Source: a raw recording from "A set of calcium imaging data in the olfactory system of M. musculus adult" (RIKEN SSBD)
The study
The collection holds in vivo two-photon GCaMP recordings from living adult mice, covering sensory neuron cell bodies, their axon terminals in olfactory bulb glomeruli, and mitral/tufted cell dendrites and cell bodies. It was made to compare activity during nasal airflow with activity during odors at several dilutions.

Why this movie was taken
It is one trial of many, labelled increased nasal airflow (rates unknown); a companion trial used amyl acetate. The field is olfactory bulb glomeruli, with signal inferred to be from mitral/tufted cell dendrites. GCaMP (variant not recorded) brightens when calcium rises. Artificial sniffing, one cycle per 0.6 s, is inferred. Stimulus times are not recorded; onset at about 43 s is inferred from other trials, and the offset is unknown. Both panels show the same 473 x 24 µm strip, 0.66 µm per pixel. Top: gray fluorescence, fixed contrast, lightly smoothed. Bottom: dF/F against the mean of 36-41 s, 4 µm blur: black no change, red +30%, yellow +80%, white +150% or more, blue -25%, cyan -50%. 257 frames, 0.109 s apart, each the mean of 3 scans, cover 36.0 to 63.8 s of a 70 s recording. Motion and bleaching are uncorrected, so tissue shifts can mimic signal changes. The trial was not selected for its content and may be uneventful.

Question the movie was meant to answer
Does glomerular calcium signal change when nasal airflow is increased and, if so, where, when and in which direction?

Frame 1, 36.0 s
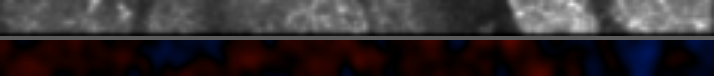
The strip cuts across a row of olfactory bulb glomeruli, the neuropil balls where axons of sensory neurons sharing one odorant receptor release glutamate onto mitral and tufted cell dendrites. GCaMP here probably sits in those dendrites, so its brightness would report the bulb's output neurons after local periglomerular and short-axon cell inhibition has shaped their input. Two strongly fluorescent glomeruli, the complete one about 60 µm wide, lie side by side near one end, with a dark gap between them that probably holds juxtaglomerular cell bodies or a vessel. Dimmer, mottled glomeruli fill much of the rest; their resting brightness reflects indicator expression and focus as well as calcium, so it does not rank activity.

Other work shows that many olfactory sensory neurons respond to mechanical pressure as well as odor, so stronger airflow could excite some glomeruli, while lateral inhibition could quiet others. This trial tests that without added odorant.

The dendrites now appear to be at rest: small rises and dips of mostly under 30% form a patchwork, including a dip within the outermost bright glomerulus. This frame falls inside the baseline window, so sniff-locked fluctuation, noise or slight tissue movement could each explain these patches.

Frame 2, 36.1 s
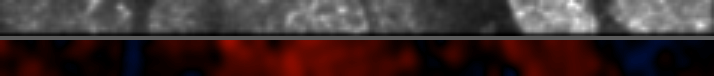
Mitral and tufted cell dendrites in several neighbouring glomeruli probably share a small calcium rise, still before any inferred stimulus. Within about 0.1 s, GCaMP goes from about 3% to 10-12% above baseline across the dim and mottled glomeruli mid-strip, reaching about 15% locally, and more weakly in the complete bright glomerulus. The outermost bright glomerulus does not join in and stays close to or slightly below baseline, so the rise is not a uniform brightening of the strip.

One candidate is an inhalation: in other work, sensory axon terminals and tufted cell calcium lock to the sniff even without odor, partly through mechanosensation (PMC7378796). That would make the earlier "at rest" mean rhythmic activity around a baseline rather than silence. The glomerular outlines hold still, which argues against sideways tissue movement, but a small focus change could do the same. Recurrence near every 0.6 s would favour sniffing.

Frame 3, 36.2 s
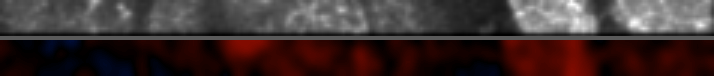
The shared rise in the mid-strip glomeruli is already waning: GCaMP in the mottled glomerulus slips from about 12% to 7% above baseline within one frame, and in its dim neighbour from about 10% to 8%. A fall of this size in 0.1 s is within reach of a fast indicator (GCaMP6f decays over roughly 150 ms, PMC7378796), so it could be calcium clearing from mitral and tufted cell dendrites after an inhalation. Noise or a focus change could still produce it.

The complete bright glomerulus behaves differently, still climbing from about 8% to 11%, while its outermost neighbour moves from just below baseline to about 5% above. Dendrites in the complete glomerulus could be receiving later or longer sensory input, but two frames cannot separate this from slow drift. All of this still precedes the inferred stimulus.

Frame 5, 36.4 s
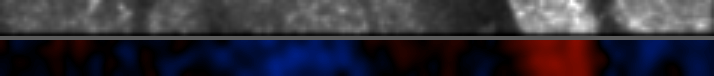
Neighbouring glomeruli are moving in opposite directions. In the mid-strip group, GCaMP keeps falling, from about 7-8% above baseline through zero to about 6-8% below it. With the drop already noted, that makes a progressive decline over about 0.3 s. It looks like the falling phase of a sniff cycle, as dendritic calcium is cleared; a rhythm averaged into its own baseline should dip below zero between inhalations.

The complete bright glomerulus instead stays about 15% up, strongest midway through the interval, and the rise follows its borders while its outline stays put. That argues against sideways drift and favours its mitral and tufted dendrites having stronger or later input, though a local focus change remains possible. The outermost glomerulus slips from about 5% above to 5% below baseline. Lateral inhibition could contribute to these dips, but nothing here demonstrates it, and a full cycle has not yet passed.

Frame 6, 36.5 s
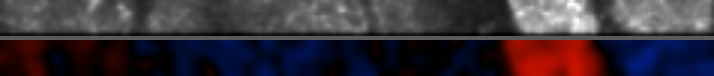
Mitral and tufted cell dendrites in the complete bright glomerulus probably carry a still-growing calcium rise. GCaMP there climbs from about 15% to 22% above baseline and fills the glomerulus. Having built over about 0.5 s from near zero, this is harder to dismiss as flicker. Its borders stay where they were, so sideways drift does not explain the rise; a focus change still could.

The outermost glomerulus sinks to about 8% below baseline, so the two neighbours diverge further. Different receptor input or lateral inhibition could separate them. The mid-strip dip becomes shallower, about 4% below baseline, which suggests its decline has ended, while the far-end glomerulus rises weakly, by about 3%. If sniffing drives the mid-strip, the complete glomerulus either follows it late or is riding on a slower change of its own. It remains pre-stimulus activity, and says nothing yet about increased airflow.

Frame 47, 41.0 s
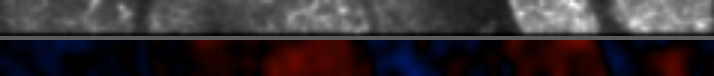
Mitral and tufted cell dendrites in the mid-strip glomeruli follow the artificial sniff rhythm. Across this interval their GCaMP swings every 0.6 s, between about 10% below and 5-13% above baseline in the mottled glomerulus, with a weaker copy in the dim glomerulus beside it. The far-end glomerulus carries a similar but much smaller swing that leads by about 0.1 s. Such regular timing and different phases fit inhalation-driven input reaching each glomerulus through its own receptor type; pulsing focus is a weaker alternative, since the outlines hold still and the outermost glomerulus shows no such rhythm.

The two bright glomeruli instead change mainly over seconds. The complete one peaks near 26% above baseline at 36.8 s, falls to 15-20% below from about 37.8 to 39.2 s, then recovers to about 10% above near 40-41 s. The outermost one has brief rises of about 15-17% near 37.1 and 39.8 s, separated by a dip of about 10%. Spontaneous network or brain-state fluctuation could cause these, as could slow focus change. They set the size of change that can occur here before the airflow is inferred to rise.

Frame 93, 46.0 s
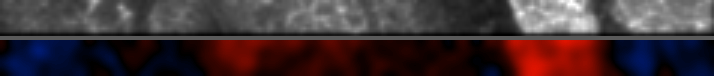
Mitral and tufted cell dendrites in several glomeruli respond strongly and abruptly at the inferred airflow increase. The mid-strip group starts first: between about 43.1 and 43.4 s its GCaMP climbs from slightly below baseline to about 50% above, well beyond any earlier sniff swing. The complete bright glomerulus follows about 0.1-0.2 s later, rising from about 16% below baseline to 54% above at 44.0 s. The small glomerulus next to the mid-strip group, toward the far end, gains about 20%, and the far-end glomerulus only a brief 8%. Outlines hold still, so the rise is not sideways movement. Pressure-sensitive sensory axons could supply this drive, as could trace odor in the stronger air stream.

The response rides on the sniff rhythm, peaking every 0.6 s, and shrinks with each cycle. Mid-strip peaks fall from 50-55% to about 29% by 45.8 s, and the trough at 46.0 s is within 5-10% of baseline. Adaptation of glutamate release is common in other work with repeated odor inhalations (PMC8059884) and could act here. The complete glomerulus is still about 20% up.

The outermost glomerulus goes the other way, dimming to 10-16% below baseline from about 43.7 s, then partly recovering. Lateral inhibition, reduced input or its slow drift could do this; it had dipped nearly as far before.

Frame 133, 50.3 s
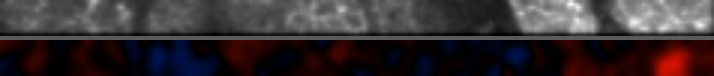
The mid-strip mitral and tufted dendrites have settled into a smaller, sustained response. From about 46.5 to 50 s their mottled glomerulus peaks at about 20% above baseline on each 0.6 s cycle and returns to about zero, against a pre-stimulus swing of roughly 10% either side. Both peak and trough are therefore lifted by about 10%, while the swing itself is only slightly larger. This fits sensory drive that has adapted but not ended. The dim glomerulus beside it peaks at about 25% at 49.9 s.

The complete bright glomerulus also swings with the sniff, between about 20-30% at its peaks and near baseline at some troughs, lagging the mid-strip group by about 0.1 s. In other work inhalation-linked glutamate input varies in latency and duration between glomeruli (PMC8059884), so a lag is plausible without inhibition.

The outermost glomerulus stays dim, down to about 16% below baseline, until about 47.5 s, then returns to baseline and brightens to about 23% near 49.8 s, without following the sniff. One patch within it stays near 20-25% as the rest fades, perhaps a dendritic tuft with its own activity or one brought into focus. Lasting suppression is unlikely.

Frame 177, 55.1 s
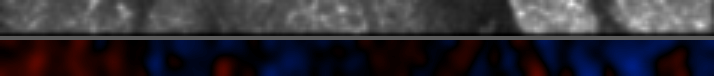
The sniff-locked response in mid-strip mitral and tufted dendrites fades further but has not ended. In the mottled glomerulus the peaks decline from about 20% above baseline to 11-16%, and the troughs deepen from about 2% to 4-9% below. Their mean still lies about 5% above baseline, so slow adaptation of sensory input explains this better than a return of airflow to its starting level. Bleaching could add to it.

The complete bright glomerulus swings between about 12-24% above baseline and a few percent to either side of it, reaching 24% at 52.5 s and rising and falling about 0.1 s after the mid-strip group. This supports a shared sniff drive with later or slower input in that glomerulus. The far-end glomerulus, which barely joined the onset, now shows a growing rhythm with peaks of 8-9%, leading the mid-strip by about 0.1 s, so its dendrites may be gaining input as the others lose it.

The outermost glomerulus stays within about 8% of baseline and shows no matching swing. Its earlier bright patch has weakened to only slightly above its surroundings.

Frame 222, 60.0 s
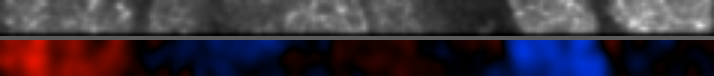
The excitation of mitral and tufted dendrites ends abruptly, probably because the added airflow stops. After a last ordinary sniff peak at 55.3 s, mid-strip GCaMP drops below baseline, and by 57 s its mottled glomerulus swings between about zero and 16% below. The complete bright glomerulus falls to 17-19% below baseline from 55.8 to 56.1 s and, apart from a brief return near 59 s, stays low. In the companion odor trial the responses collapse at about the same moment, which favours a common stimulus end over chance drift. The undershoot could reflect sensory axons still adapted, less transmitter release, or inhibition. The 0.6 s rhythm persists mid-strip.

Glomeruli at both ends gain signal as these fall. The outermost one, with no sniff rhythm, bursts to about 29% at 55.5 s and 39% at 58.3 s, each burst lasting about a second, before returning to baseline by 59.8 s. The far-end glomerulus rises from 55.9 s to about 21% at 57.1 s and keeps swinging with the sniff, between about 5% and 16% at the end. Release from lateral inhibition is a candidate for both. Uniform bleaching cannot explain opposite signs, but local focus change remains possible.

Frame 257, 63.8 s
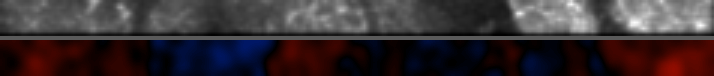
Mitral and tufted dendrites mid-strip still follow the sniff rhythm and are returning to their pre-stimulus range. The mottled glomerulus swings between about 5-10% below and 5-12% above baseline, including a dip of about 6% at 63.4 s and a peak of about 10% at 63.7 s, so its undershoot has worn off; the dim glomerulus stays slightly low. The complete bright glomerulus reaches about 23% below baseline at 60.5 s, then fluctuates between there and a brief 7% above, ending near baseline. Its depression is therefore not permanent.

The outermost glomerulus keeps producing bouts, to about 32% near 60.9 s, 20% near 62.1 s and 26% near 63.3 s, at intervals longer than one sniff. This looks more like spontaneous or network-driven activity than inhalation input, though its texture sharpens slightly and focus may contribute. The far-end glomerulus loses part of its late rise, from peaks of about 16% to 10%, but keeps its rhythm.

The clearest candidate airflow response remains the abrupt excitation of the mid-strip and complete bright glomeruli at about 43.2 s, which adapted while it lasted and ended near 55.4 s. One trial cannot establish whether pressure or trace odor drove it.

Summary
In olfactory bulb glomeruli, sensory axons excite mitral and tufted cell dendrites, while local interneurons shape that input. GCaMP, probably in those dendrites, shows glomeruli behaving as separate units. Before 43 s the mid-strip group swings about 10% either side of baseline every 0.6 s, matching the inferred sniff; the complete bright glomerulus drifts between about +26% and -20%, and the outermost between about +17% and -14%. At about 43.2 s the mid-strip group jumps to 50-55% above baseline and the complete bright glomerulus, slightly later, to 54%. Both responses ride on the sniff rhythm, shrink over about 3 s to mid-strip peaks of 20-29%, and persist weakly until about 55.4 s. They then drop below baseline, the complete glomerulus to about -20%. The mottled mid-strip glomerulus recovers by the end.

The outermost glomerulus, sampled by the kymograph, does the reverse. It stays below baseline from about 43.4 to 47.5 s, brightens near 49.8 s, and bursts to 20-39% at 55.5, 58-59, 61 and 62-63.5 s. The far-end glomerulus, almost silent at onset, rises to about 21% after 55.9 s.

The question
Yes, signal changes at the inferred airflow increase, selectively and mostly upward. The mid-strip dim and mottled glomeruli and the complete bright one rise from 43.2 s, their smaller neighbour toward the far end gains about 20%, the far-end glomerulus barely responds, and the outermost one dims by up to 16%. The excitation exceeds all earlier fluctuation, adapts, and ends near 55.4 s. In the companion amyl acetate trial, responses start near 43.5 s and end at about the same time. There the mottled and complete bright glomeruli respond too, but the dim one barely does, and a different glomerulus dominates. This shared window and different map argue for stimulus-driven activity over focus change; the outlines stay put.

What the airflow acts on is not shown. Mechanosensitive sensory neurons could respond, as could odor traces in the stream. Airflow changes alone can alter spontaneous mitral/tufted firing in rats (PMC3027679). The outermost dimming is weaker evidence: similar dips precede the stimulus and one occurs over the same seconds in the odor trial. Stimulus times are unrecorded, and this is one trial.

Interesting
1. Responding glomeruli undershoot at the end of the stimulus while both end glomeruli brighten. Release from lateral inhibition could link these, but other work finds that suppressed mitral/tufted calcium is nearly always matched by reduced glutamate input (PMC8059884), and strong lateral inhibition is scarce (PMC6367436). I am confident of the opposition and unsure of its cause. Imaging glutamate and calcium together, with and without GABA receptor blockers, would test it.

2. The outermost glomerulus has bouts of about 1 s with no sniff rhythm, unlike its neighbours. Intrinsic bursting of its tufted cells is a guess; focus is a rival. Recording with a calcium-insensitive marker and with airflow stopped would test it.

3. Glomeruli share the 0.6 s period but not its phase: the complete bright one lags the mid-strip by about 0.1 s and the far-end one leads by about 0.1 s, and the odor trial repeats this order. I am fairly confident of the order, less of its origin in input timing. Faster scans aligned to recorded airflow, in identified mitral or tufted cells, would test it.

